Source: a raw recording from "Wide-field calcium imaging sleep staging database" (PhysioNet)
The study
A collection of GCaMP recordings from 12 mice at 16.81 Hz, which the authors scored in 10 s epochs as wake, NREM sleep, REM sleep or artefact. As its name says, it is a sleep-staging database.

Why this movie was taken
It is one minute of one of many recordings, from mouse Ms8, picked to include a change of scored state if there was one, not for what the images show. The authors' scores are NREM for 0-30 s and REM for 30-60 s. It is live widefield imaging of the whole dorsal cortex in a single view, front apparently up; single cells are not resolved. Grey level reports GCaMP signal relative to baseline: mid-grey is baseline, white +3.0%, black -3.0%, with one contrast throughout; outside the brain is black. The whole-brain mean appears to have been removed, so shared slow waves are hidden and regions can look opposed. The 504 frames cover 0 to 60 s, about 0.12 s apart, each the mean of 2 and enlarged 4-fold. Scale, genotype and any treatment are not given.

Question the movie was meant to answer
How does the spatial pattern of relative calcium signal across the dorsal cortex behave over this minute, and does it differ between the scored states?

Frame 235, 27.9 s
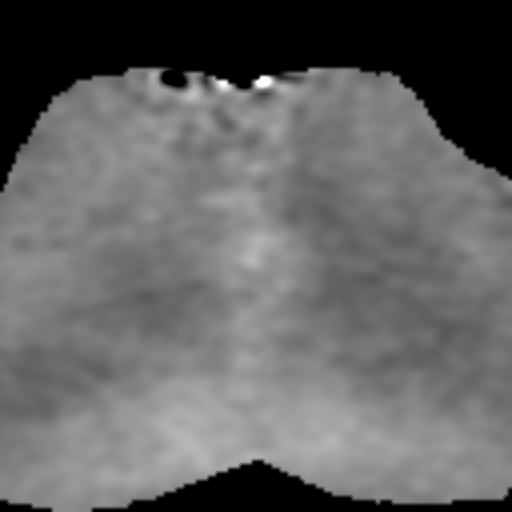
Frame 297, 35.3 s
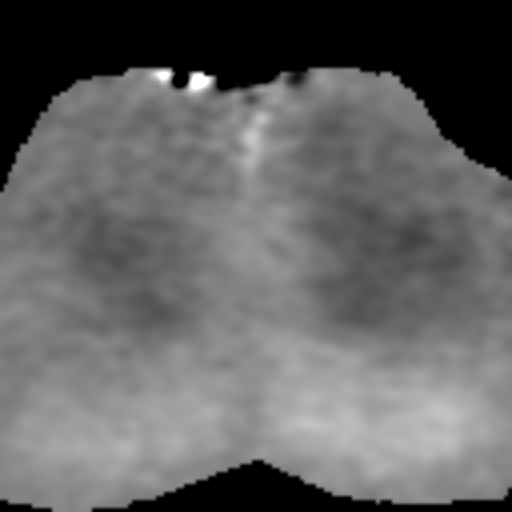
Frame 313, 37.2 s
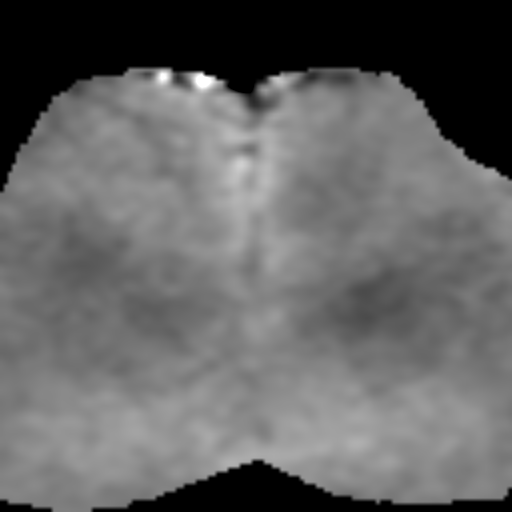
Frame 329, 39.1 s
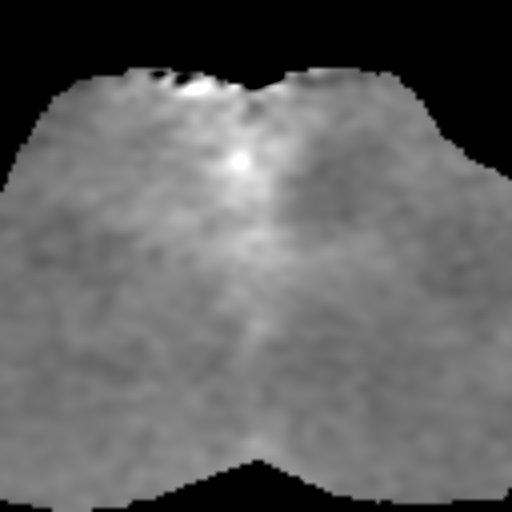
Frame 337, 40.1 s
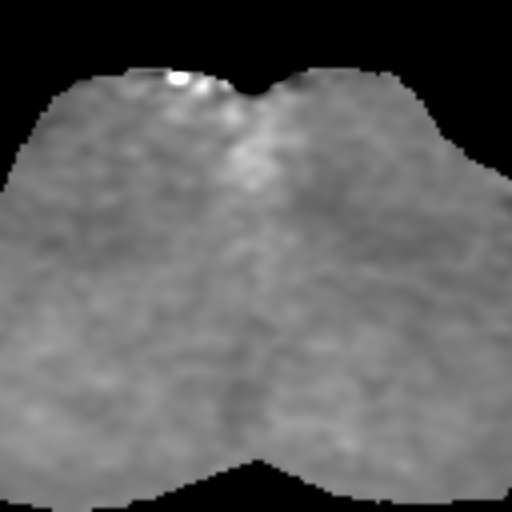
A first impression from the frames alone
The region opposing posterior cortex moves outward and then forward through the pre-REM to REM passage. Seen in frames: paired lows sit close to the midline in central cortex at 25.6 and 32.4 s, lie broader and further out at 35.3-35.9 s, lie clearly lateral at 44.4-46.2 s, and lie anterolateral at 54.2, 56.5 and 58.7 s. Posterior or visual cortex is relatively active at most of these times. The notes name each low but do not link them. Inference: REM may not oppose visual cortex to one fixed sensorimotor network; the relative quieting could pass from trunk or limb areas to whisker and then orofacial or motor areas as the episode deepens. Alternatives are separate configurations sampled by chance, a slow blood-volume map underneath, or the growing medial frontal lead reshaping the mean-removed low. The path is not strictly smooth: at 37.2 s the lows lie further back, and 49-53 s shows another pattern.

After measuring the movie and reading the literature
REM-sleep quiet zone shifts forward, not steadily outward
In two REM entries of one mouse, but in neither movie of a second mouse as a full path, the cortex that looks quietest while the back of the brain looks active lies in central or lateral cortex at first and in front-side cortex about 25 seconds later; this is a slow change of unknown cause, possibly partly blood, and both positions also turn up outside REM sleep.

The decisive tests could not be run: no haemodynamic channel, no retained global mean, no atlas landmarks and few REM bouts. What follows is a description of a relative signal.

The first reader saw something real but over-joined it. In Ms8_fc6, when posterior cortex is bright, the paired lows lie in central cortex at about 25-32 s, lateral cortex at 36-47 s and anterolateral cortex at 54-60 s. The outward part is 8 px on the left and 14 px on the right; the forward part is about 15 and 24 px. The forward part occurs across a visual-low interval, so its route is unseen. The order is not clean: one early low is posterior-lateral and an NREM event is already anterior-medial.

The other Ms8 NREM-to-REM movie repeats the forward shift at nearly the same time after scored onset, but not the outward one; on its right side some forward movement comes earlier. Neither Ms6 movie shows the path. Thus forward shift 2 of 2 in Ms8, full path 1 of 4 REM movies. In surrogates that keep the maps and spectra, a forward shift as large on both sides appears in 1 of 253 and 3 of 252, so drift among slow configurations seldom gives it, with the reservation that I chose the windows after seeing fc6.

Two results count against a REM-deepening story. In the wake/NREM movies of the same mouse, visual-high periods also show anterior lows (fc4) and occasional central ones (fc1). And at 0.5-3.5 Hz posterior cortex opposes much the same anterior territory throughout, with phase-to-phase correlations of 0.87-0.97, including in NREM. The late low may be a return to this usual opponent, after a slow central low around REM entry. The shift is not confined to the slowest signal: 0.1-0.5 Hz also moves forward, while 0.3-1.0 Hz does not do so consistently. The fast tracker responded to an injected path, but weakly from front to back.

The cause is untested. Vessel patterns in late REM and a published posterior-to-anterior blood-volume rise make a vascular share plausible; the rapid anterolateral reversal and survival of midline regression argue against it being everything. Subtracting a common mean would not move the low, but would make 'quiet' only relative.

The occipital-sensorimotor opposition and its rise before REM are published in PMC9653484. What remains is a within-bout relocation in two bouts of one mouse, worth checking across all bouts with corrected data.

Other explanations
Rivals overlap, so the percentages are not exclusive.
1. Slow neural handover from trunk/limb to whisker to orofacial/motor areas, about 12%. For: forward shift in 2 of 2 Ms8 bouts, bilateral, rare in surrogates, also in 0.1-0.5 Hz. Against: full path in 1 of 4 REM movies; anterior and central lows outside REM; no consistent passage at 0.3-3.5 Hz; no atlas registration.
2. Blood-volume front as main cause, about 30%. For: published rise begins posteriorly, reaches anterior cortex about 15 s later and darkens fluorescence; lowest band here is posterior in NREM, then central, then anterior. Against: an anterior high at about 48-53 s intervenes, anterolateral signal reverses within about 1 s, the lag is longer, midline regression leaves it.
3. Chance sampling of separate configurations, about 25%. For: 8 runs, positions seen outside REM, three non-negative fc8 maps explain 41-83% of fc6 5 s maps. Against: surrogates 1 of 253 and 3 of 252 for the forward shift; but the windows were post hoc and there is one mouse.
4. Medial-frontal lead reshaping the low, under 10%: temporal regression leaves it, and fc8 repeats the late low with medial frontal slightly negative.
5. Mean removal. If a uniform value was subtracted, it cannot move the within-frame minimum (logic), but it can make a small rise look like a low and affects which frames count as visual-high. If done by pixelwise regression it could alter the map; the method is unknown.
6. Noise, repeated frames, display scaling, under 3%.

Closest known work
Nearest: PMC9653484 (passages opened). Same: mouse widefield calcium, global signal removed; occipital/retrosplenial high against somatic sensorimotor low in REM, rising over the 20 s before REM and alternating in NREM. Different: REM summarised by one dominant component; no shift of the low with time since REM onset in the passages read. Left as new: only the within-bout forward relocation of the low, in 2 bouts of 1 mouse.
PMC13408869 (passages opened). Same: slow posterior-to-anterior change into REM that lowers fluorescence. Different: blood volume, about 15 s lag, no test of which region opposes visual cortex.
PMC6299136 (passages opened): functional ultrasound in rats, vascular surges within REM, typically 5-30 s; similar timescale, no such dorsal path in the passages read.
PMC7758068 (abstract only): large blood-volume increases in NREM and REM.

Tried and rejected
Outward drift as a general rule: 0 of 1 repeat. Medial-frontal reshaping: positions survive regression. Midline regression: little removed, a weak and confounded control. Vessel-texture amplitude: did not track the path. fc6 and fc8 being the same data: median framewise correlation 0.55, separate traces. Frame-level Spearman values discarded as autocorrelated. My first reading that only the <0.1 Hz part moves: narrowed, 0.1-0.5 Hz moves too. My first reading of a jump: narrowed, the route is unseen in fc6 and part of the fc8 right-side shift is earlier. Baseline choice matters: subtracting the 2 s before puts the late fc6 change medially (27/52, 32/58), the fc8 one anterolaterally (35/46, 35/45).
Could not be run: other REM bouts beyond the listed movies, atlas registration, haemodynamic correction, restored global mean.

